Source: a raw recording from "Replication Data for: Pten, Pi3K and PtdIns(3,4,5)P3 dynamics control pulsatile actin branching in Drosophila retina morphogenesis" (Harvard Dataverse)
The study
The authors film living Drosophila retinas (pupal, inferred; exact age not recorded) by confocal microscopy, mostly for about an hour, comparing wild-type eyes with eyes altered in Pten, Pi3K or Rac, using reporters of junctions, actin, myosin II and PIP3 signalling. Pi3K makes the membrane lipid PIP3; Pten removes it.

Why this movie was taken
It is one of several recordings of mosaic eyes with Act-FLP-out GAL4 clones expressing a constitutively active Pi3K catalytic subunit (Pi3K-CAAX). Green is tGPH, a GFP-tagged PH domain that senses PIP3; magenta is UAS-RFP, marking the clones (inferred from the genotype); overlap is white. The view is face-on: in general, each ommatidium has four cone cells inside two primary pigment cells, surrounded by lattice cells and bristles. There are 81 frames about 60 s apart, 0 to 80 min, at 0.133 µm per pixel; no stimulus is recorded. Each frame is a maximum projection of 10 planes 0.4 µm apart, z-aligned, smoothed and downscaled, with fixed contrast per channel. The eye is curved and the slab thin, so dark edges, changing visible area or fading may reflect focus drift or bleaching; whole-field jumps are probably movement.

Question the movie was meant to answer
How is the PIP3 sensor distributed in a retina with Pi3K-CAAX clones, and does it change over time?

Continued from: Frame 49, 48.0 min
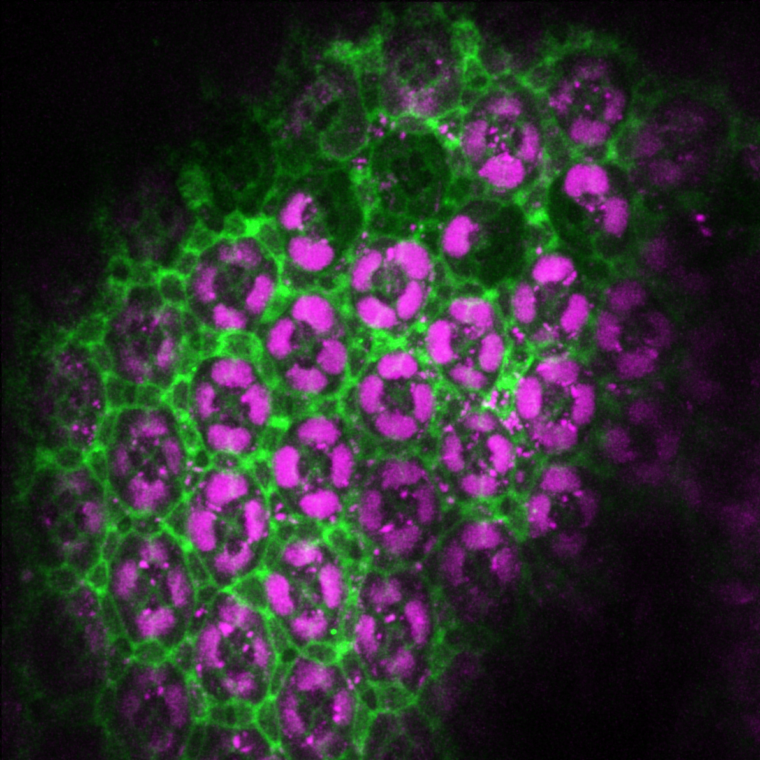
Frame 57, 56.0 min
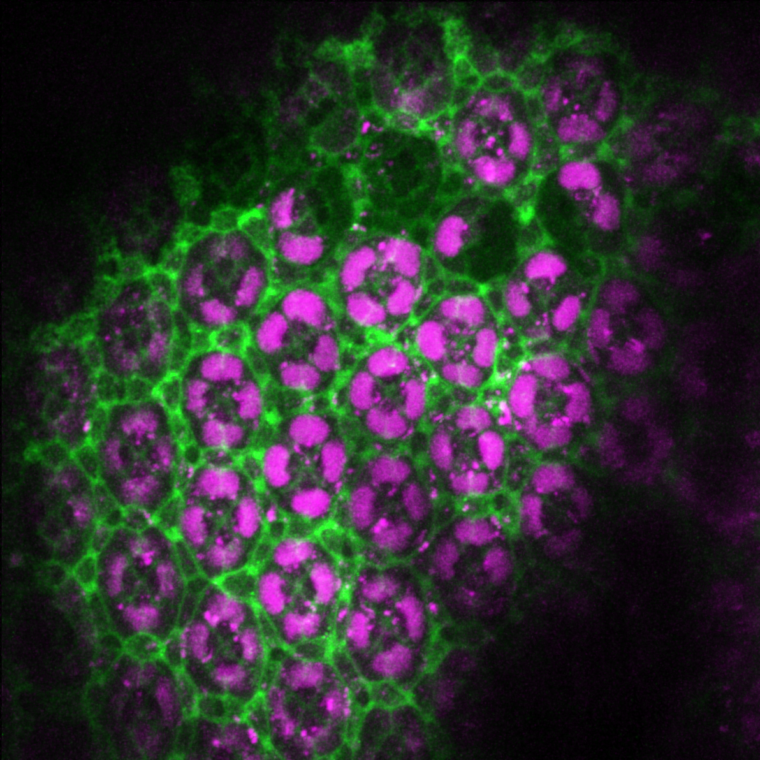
The lattice cells keep the overall PIP3 pattern while single apices change shape. Left of centre, the cell with the thick tGPH outline narrows by 56 min, but its tGPH stays about as strong, so its apex is probably contracting rather than losing PIP3. The compact bar below it shortens over the same minutes, which also fits membranes being gathered in. Where three labelled ommatidia meet below the RFP-poor band, the triangular cell beside the crossing fills in, leaving a solid tGPH knot by 56 min; narrowing of that cell is the simplest reading. At the lower left border of the band, the compact patch stretches into a curved contact by 54 to 56 min.

Right of centre, the RFP vesicles scattered at 48 min regather against a narrow tGPH contact by 52 to 54 min, and a smaller cluster remains at 56 min. This recurrence favours repeated vesicle gathering beside a persistent PIP3-bearing contact, though projection cannot show shared membrane. Cone-cell profiles at the lower left thin somewhat, so depth may contribute there; mosaic labelling and neighbour relations hold.

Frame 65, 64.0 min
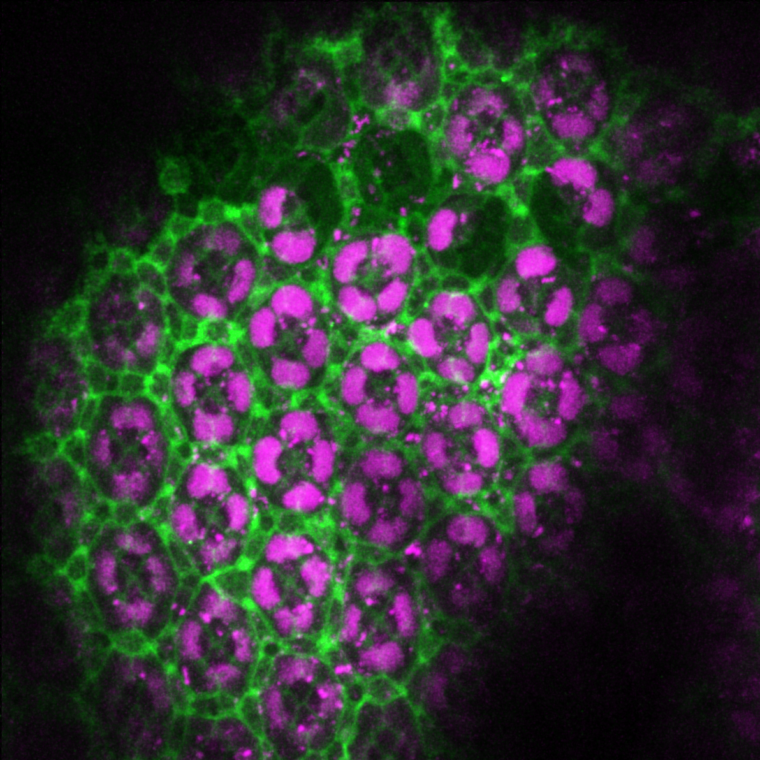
The lattice cells keep the overall PIP3 pattern, but the solid tGPH knot where three labelled ommatidia meet below the RFP-poor band begins to give way. It is at its brightest to about 61 min, then weakens and loosens, with a lower peak by 64 min. Cone-cell labelling in the surrounding ommatidia falls only slightly, so depth is a weak explanation; the small cells there may be relaxing apically, or losing PIP3. At the lower left border of the band, the stretched contact becomes patchy from 57 min and is thinner at 61 to 63 min, then a compact spot is visible again at 64 min. This brief dip is small and could reflect a slight tilt.

Right of centre, RFP vesicles gather against tGPH around 58 and 61 min and are scattered again by 64 min, repeating the earlier behaviour. RFP puncta also become more conspicuous around the RFP-free ommatidium by 63 to 64 min. Some lattice cells there may therefore belong to the clone, or have taken up vesicles from neighbours, so cone-cell labelling alone cannot define the clone boundary. Neighbour relations hold.

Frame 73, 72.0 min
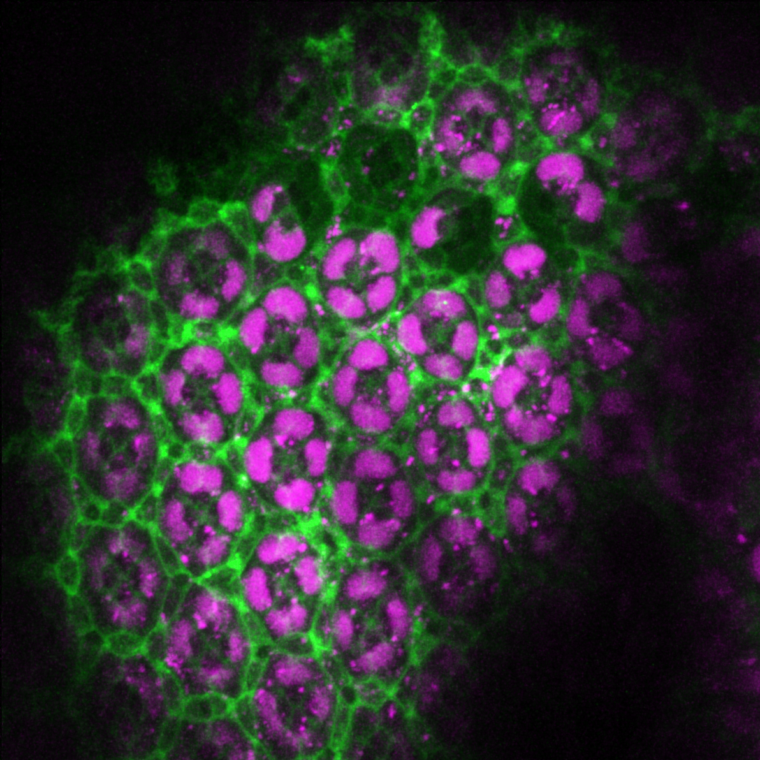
The lattice cells trade dense tGPH between sites. Where three labelled ommatidia meet below the RFP-poor band, the knot that began to loosen goes on weakening, leaving a thin, hazy crossing by 71 to 72 min. Farther down, between three fully labelled ommatidia, tGPH builds into a broad bright junction over the same minutes. Cone-cell profiles around both sites stay nearly as full, so opposite changes at similar depth point to local turnover of PIP3 or to membranes spreading at one site and crowding at the other. The lower left border of the band keeps a dense spot to about 69 min, then weakens.

Right of centre, two or three small tGPH-outlined profiles and the bright contact between them persist throughout. At 67 min RFP lines part of one outline, making a partial ring, and by 68 to 69 min it has regrouped as puncta; the cell itself stays open. The vesicles probably run along the edge of a lattice or bristle cell.

RFP puncta also appear by 71 to 72 min inside a tGPH-outlined lattice profile between two mosaic ommatidia of the band, again showing that cone-cell labelling does not define the clone boundary. Neighbour relations hold.

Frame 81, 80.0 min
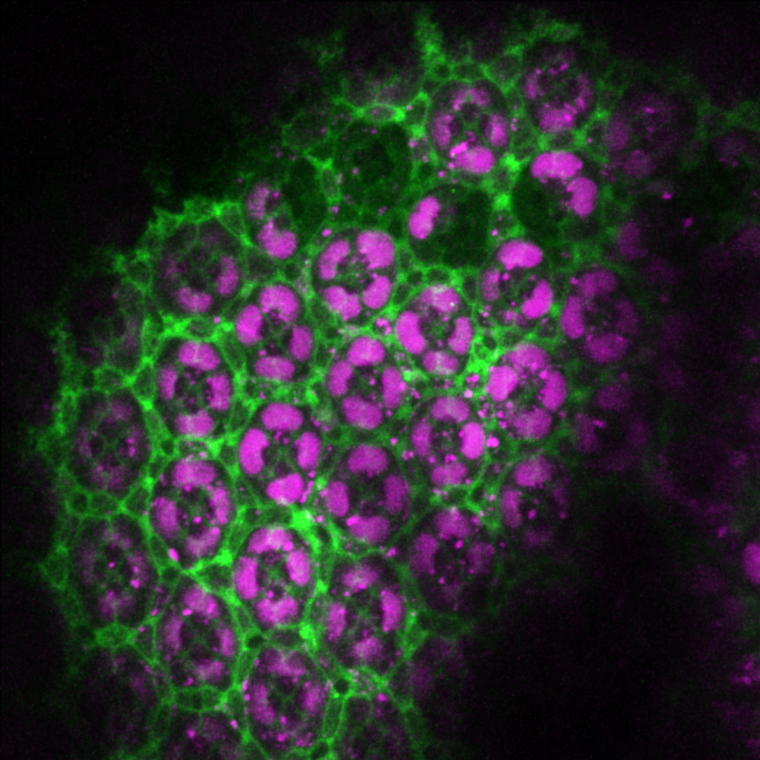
The lattice cells end the recording with their overall PIP3 pattern intact, and no tissue-wide pulse has crossed the eye. At the lattice site between three fully labelled ommatidia, tGPH is branched at 73 min, gathers into a solid patch by 76 to 78 min and stays bright at 80 min, while the total signal there hardly changes. Redistribution by apical narrowing or membrane crowding therefore fits better than fresh PIP3, though the brightest points are near the display limit.

Right of centre, RFP vesicles scatter into separate round puncta and their overlap with tGPH almost disappears while tGPH persists. The puncta inside the lattice profile in the band have also thinned out, so they do not mark that cell reliably.

Cone-cell profiles fade most along the upper left margin, while those on the right hold their level, so the eye probably tilts slightly and this is not RFP loss. Ommatidia keep their neighbours. Over the recording, contacts once bright usually stay bright for tens of minutes: in the clone-rich centre about nine in ten persist for 20 min and about seven in ten for 40 min. Without clone-free tissue at matched depth in this field, raised PIP3 remains inferred.

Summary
Pi3K makes PIP3 at the plasma membrane and Pten removes it. Here a membrane-anchored Pi3K should supply PIP3 continuously in clone cells, recruiting tGPH from cytosol to membrane. Most visible ommatidia carry RFP in all four cone cells, while a band of RFP-free and mosaic ommatidia crosses the tissue. From 0 to 80 min, tGPH is strongest along lattice-cell outlines, more so around RFP-rich ommatidia, while ommatidial interiors are dim with or without RFP. No tissue-wide rise, fall or wave appears, as expected if supply and removal balance.

The pattern is persistent: in the clone-rich centre, about nine in ten of the brightest spots are still bright 20 min later. Changes at single sites are mostly slow. A spot at the band's upper border fades from about 30 min, with little left by 48 min; a knot below the band is strong to about 61 min and weak by 72 min; contacts left of centre (by 40 min) and farther down (by 72 min) gain dense tGPH. Apical narrowing and widening or local PIP3 turnover could each explain this. Visible ommatidia keep their neighbours and RFP puncta regroup throughout. An abrupt step between 20 and 21 min, probably a refocus or jolt, exposes a more apical level, and the upper left margin fades late.

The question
The movie answers this mostly for distribution over time. tGPH is concentrated on lattice-cell membranes in clone-rich tissue, and this broad pattern does not change, while a few contacts gain or lose dense signal over roughly 10 to 20 min. Bright contacts last longer than in a wild-type eye recorded in the same study, where about half remain bright after 20 min; differences in depth and noise make this comparison approximate.

Alone, the movie does not establish that Pi3K-CAAX caused the enrichment. Lattice contacts within the band also carry tGPH, lattice genotype is uncertain because RFP does not fill lattice cells at this level, and there is no separate membrane marker. Two other recordings of this genotype support the link: at the clone edge, bright lattice tGPH stops at or near the border with RFP-free tissue, and in one its typical level is about twice that of the RFP-free side. tGPH responds to PIP3, but in mammalian relatives this kind of PH domain can also bind active Arf proteins (PMC4640550), so the signal is not purely a measure of PIP3.

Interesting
First, RFP vesicles repeatedly gather beside a tGPH-rich contact right of centre (35, 42 to 46, 52 to 54 and about 58 to 61 min), then scatter. This could mark a trafficking site in a lattice or bristle cell. I am moderately sure of the recurrence, less of the mechanism. Faster single-plane imaging with endosome and lysosome markers would test it.

Second, fully RFP-labelled cone cells show little tGPH, apart from fine seams, although neighbouring lattice cells are bright. Cone cells may remove PIP3 more effectively, or this level may sample their bodies below the tGPH-rich membrane. I favour depth, with low confidence. Full stacks with a membrane marker, in control and Pten-deficient clones, could decide.

Third, constant Pi3K may not only raise PIP3 but also slow its turnover at contacts, since bright sites last tens of minutes here and only minutes in the wild-type eye. The persistence is fairly secure, the cause a guess. Matched-depth imaging of control and Pi3K-CAAX clones with tGPH, myosin II, a junction marker and a PIP3-blind PH mutant would test it.

